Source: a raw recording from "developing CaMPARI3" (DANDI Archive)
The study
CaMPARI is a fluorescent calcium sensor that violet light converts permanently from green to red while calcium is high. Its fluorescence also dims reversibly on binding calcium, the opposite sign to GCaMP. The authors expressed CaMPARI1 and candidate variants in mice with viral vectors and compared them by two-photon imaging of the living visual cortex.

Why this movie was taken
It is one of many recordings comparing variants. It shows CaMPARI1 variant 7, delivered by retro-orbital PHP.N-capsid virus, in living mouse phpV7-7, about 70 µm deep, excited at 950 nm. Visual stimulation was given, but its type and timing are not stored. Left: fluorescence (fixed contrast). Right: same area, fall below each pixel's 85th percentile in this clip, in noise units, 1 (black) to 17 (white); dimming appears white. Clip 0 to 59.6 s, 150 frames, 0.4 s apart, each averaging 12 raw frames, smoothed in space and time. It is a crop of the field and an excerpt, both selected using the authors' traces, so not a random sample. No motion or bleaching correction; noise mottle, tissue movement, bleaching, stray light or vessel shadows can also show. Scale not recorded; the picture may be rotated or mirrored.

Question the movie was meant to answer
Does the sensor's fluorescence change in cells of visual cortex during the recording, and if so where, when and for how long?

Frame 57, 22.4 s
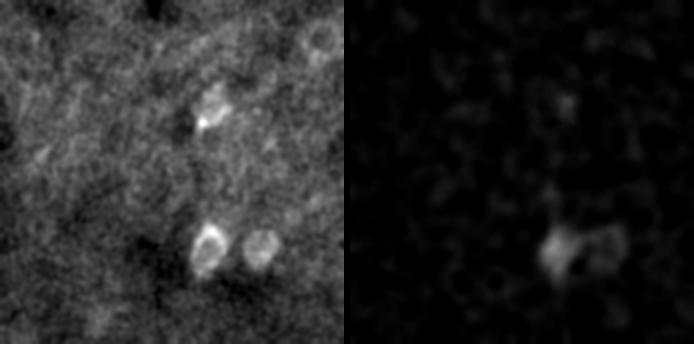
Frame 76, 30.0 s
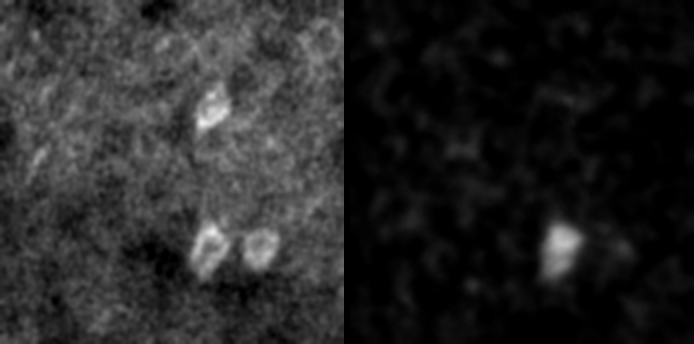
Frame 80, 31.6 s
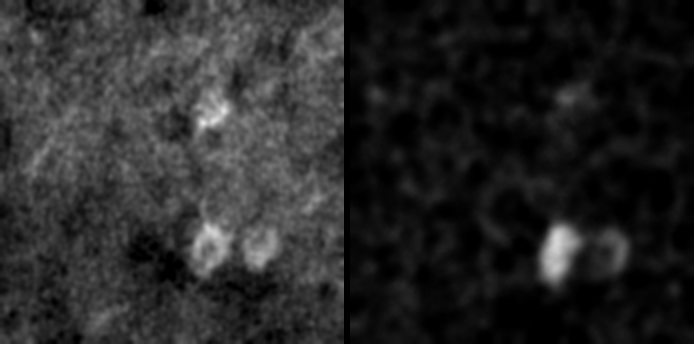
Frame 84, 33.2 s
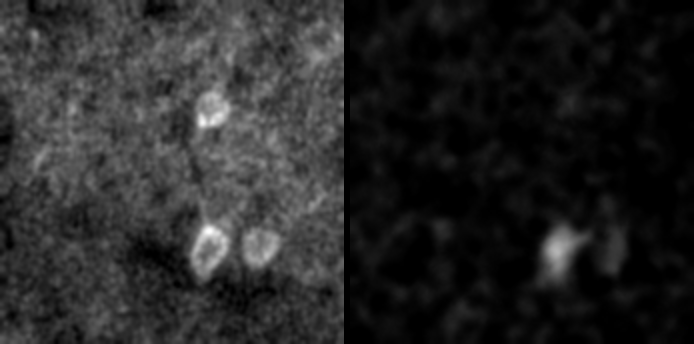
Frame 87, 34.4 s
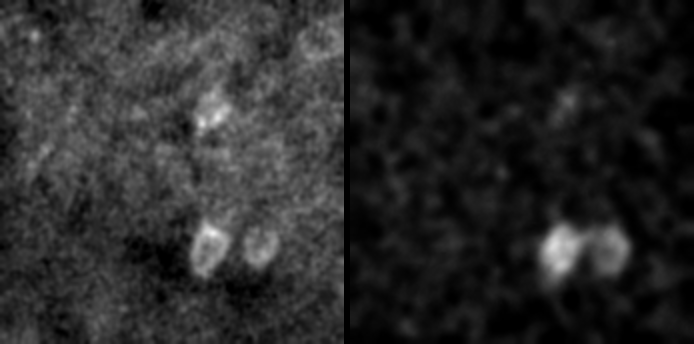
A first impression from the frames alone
About 30 s of reversible CaMPARI dimming that builds in steps before ending. Seen: the soma's fall is continuous from about 19 s. It strengthens near 22.4, 25, 30 to 31.6, 35 and 38 to 40.8 s with partial recoveries between, then declines until a bright closed rim is back by about 49 to 51 s. Earlier measurements give about 43% contrast loss at the lowest point. Known: calcium binding dims CaMPARI and unbinding restores it, so bleaching or permanent photoconversion would not recover. Inference: repeated spike bursts arriving before calcium is cleared would sum into such a staircase. Steps a few seconds apart could reflect repeated stimulus presentations, spontaneous up-and-down firing, or abnormal prolonged activity in an overexpressing cell.

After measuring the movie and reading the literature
Neighbouring neurons dim together for half a minute
In one of six clips, three of four measured neurons in a mouse's visual cortex dimmed together over some 20 to 30 seconds and partly brightened again within a few seconds, as a rise and fall of calcium would produce, although the cause was not tested.

Calcium was not independently measured here: there is no calcium-insensitive label, spike recording, z-stack or stimulus timing. What is seen is a shared, partly reversible loss of green light in 3 of 4 measured cell bodies, in one of six clips.

CaMPARI dims when it binds calcium. The larger of the paired cells loses about half of its contrast by 38 s and regains roughly 60% of that loss by 47-51 s. Corrected for slow decline the dip is 41%, lasting about 26 s, close to the first reader's figures; the raw fall of the region is about 17%. It lies 20 standard deviations beyond 400 background patches measured in the same way.

It is not one cell's story. The smaller neighbour dims by 48% and a third cell, about 70 raw pixels away, by 26%, with lowest points within half a second. A fourth does not dip, though a dip of the third cell's size should have been visible. Contrast never returns fully, which fits slow bleaching or residual activity.

The staircase is only partly real. Falls near 20 and 30 s in the larger cell, and at 34 s in the other two, exceed noise; the rest are near it or shared with small field-wide changes. Clearer is the shape: a build over some 20-30 s, then half-recovery in all three cells between 42.4 and 43.6 s.

Sideways movement does not explain it, since lost light follows each cell's brightness. Axial movement remains possible: background sharpness falls about 5% near 36-38 s, bright non-soma pixels dip slightly more than dim ones, and the larger cell's centre moves about a pixel. I give it about 15% as main cause. Smoothing and averaging are far too brief to create the event, but the clip was selected for its clear dip.

The stimulus clock is uncertain. An 8 s rhythm appears in the background of 3 of 6 clips, but one has a different phase and neither clip of this mouse shows it. It matches a published grating option. Here an 8 s rhythm of 20% of contrast would almost always have been detected in the three cells, but 5% would not. Large trial-by-trial steps are thus unlikely; small or direction-selective responses are not excluded.

The best account is a prolonged calcium rise shared by neighbours. Whether bursts, brain state, stimulation or overexpression caused it is untested. The nearest paper opened, PMC9871923, already shows CaMPARI dimming in visual cortex during gratings. What is left is one unusually long, shared case; in the other clips runs last 6 s at most, against 27, 12 and 8 s here.

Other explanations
1. Axial tissue movement as the main cause (about 0.15). For: synchrony, the 5% sharpness dip, the 1.6% against 0.9% structure effect and A's 1 px centre shift. Against: D does not dip (z -0.8), A's spread hardly changes (6.9 to 6.7 px), and 4 px blur lowers A's contrast by only 14%. Blur only approximates defocus, and the three cells could leave the plane differently from D. Needs a z-stack. 
2. Stimulus-driven steps (about 0.15). For: visual stimulation was given. Against: no 8 s rhythm above about 20% of contrast in A, B or C. Not excluded: direction-selective or other-paced stimulation, or small responses. 
3. Bleaching or photoconversion: fits the residual loss of 13-20% but not the reversible part. 
4. Vessel shadow, blood volume, laser power or stray light (about 0.05). For: dark vessel-like patches near the pair; fast cell and background changes are correlated (0.34-0.45). Against: non-soma pixels dip 0.9-1.6% raw, and the cells' fast fractional changes are 1.7-2.2 times the background's. 
5. Aberrant activity from sensor overexpression (about 0.1, within the calcium account). For: prolonged shared event. Against: no consistent lag, within 0.4 s sampling; an opened paper finds virus-related microwaves in hippocampus, not neocortex, with other sensors. Not testable here. 
6. Single smooth dip plus noise in place of a staircase: viable beyond the 20, 30 and 34 s falls.

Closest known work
Nearest opened: PMC9871923 (in part): CaMPARI1 and 2 in mouse V1 at 950 nm; reversible dimming in some neurons during gratings, median peak response about -0.105 for CaMPARI1. Same: sensor family, region, sign. Differs: trial responses within 4 s; passages read report no half-minute shared episode and no variant 7. Left as new: one long, shared episode in 3 of 4 cells in one clip. 
PMC6202339 (opened in part): CaMPARI2; V1 responses to 4 s gratings with 8 s blank; slow calcium unbinding of CaMPARI1. No long shared episode in passages read. 
PMC11265795 (opened in part): aberrant travelling microwaves after viral sensor expression, in hippocampus, not neocortex; other sensors. 
PMC10570384 (opened in part): CaMPARI photoconversion maps; dynamic recording only mentioned. 
PMC5550430, PMC7835516, PMC7329332 (search openings only): prolonged or state-dependent cortical population activity, including V1 seizures and anaesthesia, at other scales.

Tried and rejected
Whole-frame and background-only registration; displacement, blur and scaling models. Fine streaks as calcium-poor references gave inconsistent declines (late values 0.73-0.96), so they are not clean controls. A pooled period scan peaking at 8 s was not trusted because its filter could favour that band; it was redone per movie with a cubic detrend and autoregressive surrogates, then its sensitivity was measured by injection. About 35 series were tested without multiple-testing correction; only rec_15979607 is far beyond that. Rejected: the single-cell framing and full recovery. Processing check: 0.4 s smoothing and 12-frame averaging cannot make a 26 s dip confined to somata. The excerpt was chosen for its clearest dip, which selects for size and isolation. The right panel's percentile baseline turns bleaching into apparent late dimming, so all measurements used the left panel. Left values are 8-bit, compressed and slightly clipped at the top (at most 227 saturated display pixels per frame in the whole picture), which could slightly understate dimming.

